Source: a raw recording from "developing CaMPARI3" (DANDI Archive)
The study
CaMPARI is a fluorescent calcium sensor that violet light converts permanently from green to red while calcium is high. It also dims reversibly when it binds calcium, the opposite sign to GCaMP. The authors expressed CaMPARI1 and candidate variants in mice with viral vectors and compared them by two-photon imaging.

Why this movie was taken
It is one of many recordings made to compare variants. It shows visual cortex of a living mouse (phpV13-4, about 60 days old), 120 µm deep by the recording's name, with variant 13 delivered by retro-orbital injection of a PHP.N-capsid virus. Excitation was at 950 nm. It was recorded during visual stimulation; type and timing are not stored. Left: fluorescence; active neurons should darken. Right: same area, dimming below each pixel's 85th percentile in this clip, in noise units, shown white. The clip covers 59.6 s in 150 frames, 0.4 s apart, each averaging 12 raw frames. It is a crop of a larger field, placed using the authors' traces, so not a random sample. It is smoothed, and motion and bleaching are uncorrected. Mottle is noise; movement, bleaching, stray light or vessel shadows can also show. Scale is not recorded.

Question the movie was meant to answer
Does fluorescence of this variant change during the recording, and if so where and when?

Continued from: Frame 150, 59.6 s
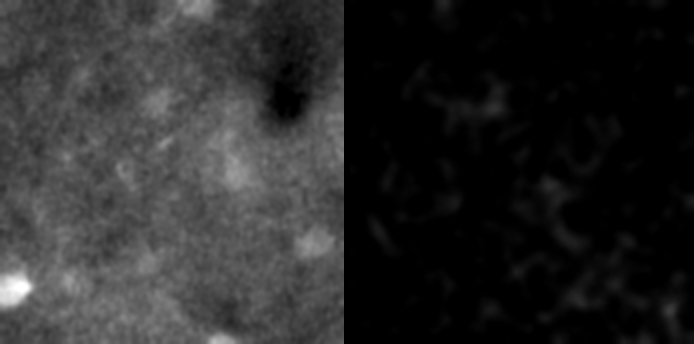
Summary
In these visual cortex neurons, spikes open voltage-gated channels. The calcium that enters makes calmodulin grip its peptide, which dims CaMPARI variant 13; clearance lets it brighten again. Most of the tissue rests bright, with quiet points near 5, 13, 20–21, 28, 36–37, 44 and 53 s.

One soma, above and left of the central one, responds clearly twice. It dims from about 9.2 to 13.5 s, by 22% at 10.4 s, and from 38.4 to about 43 s, by 28% at 39.2–39.6 s. It also dims by about 13% at 18.0–18.4 s. Other somata dim with the neuropil but go about twice as deep or more: the cut-off lower-edge cell near 16, 23, 39, 47–48 and, most strongly (23%), 56 s; the right-hand cell near 16, 23, 47–48 and 56 s (11–14%); the faint upper-left cell near 16–17 and, less deeply, 47–48 s; and the faint cell beside the bright edge cell near 39.6 and 56 s (15%).

The neuropil dims repeatedly, by 4–8%, deepest near 15.2, 23.2, 31–33, 39.2, 46.8 and 55.6 s, with weaker dips near 7 and 10 s, and recovers each time.

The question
Yes for whether, where and when. Variant 13's fluorescence changes reversibly, in particular cells and across the neuropil. The main responder is the firm evidence: it sinks into the neuropil at 10.0–10.8 and 38.8–41.6 s while the tissue stays in register, and is back near its surroundings by 14.4 and 44.0 s. The lower-edge cell is good but cut-off evidence. The neuropil reaches the same brightness near 5, 28 and 53 s, so bleaching is not dominant. Movement is also a poor explanation: sideways shifts are negligible and changes in cell outlines are close to what noise gives, though slow focal drift cannot be excluded. Stray light would not scale with local brightness as the shared dimming does, and a loss of excitation would not spare the bright edge cell, which loses about a third as much as the rest. Small changes in blood volume could add to the neuropil part. Without stimulus times or spike recordings, visual driving cannot be proved, and one variant alone cannot be ranked.

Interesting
1. The neuropil begins to dim every eight seconds, near 6, 14, 22, 30, 38, 46 and 54 s. Another recording of this mouse at 80 µm and one of variant 17 in a different mouse dim at the same point of an eight-second count from the start of recording; recordings of variants 11, 12 and 18 show no consistent dimming there. Earlier CaMPARI1 recordings used 4 s gratings separated by 4 or 8 s of grey (PMC9871923), and grating responses of neuropil are more reliable than those of nearby somata (PMC5519560). Stimulus-locked input is therefore the likeliest cause. I am sure of the rhythm and fairly confident of the cause; stimulus timestamps would settle it.

2. The main responder's two strong events each last about four seconds at half depth, with a shoulder during recovery. The neuron may fire in successive bursts, with slow sensor recovery prolonging the signal. The duration is secure, the cause of the shoulder is not. Cell-attached recording during imaging would separate firing from sensor kinetics.

3. The main responder skips most neuropil cycles, and its three events begin at different times within a cycle. The bright edge cell dims least. The first could be stimulus selectivity or unreliable firing; the second could be silence, another cell type or poorly responsive, overexpressed sensor. These are guesses. Repeated known stimuli would test selectivity; cell-type labelling and driven spiking would test the bright cell.

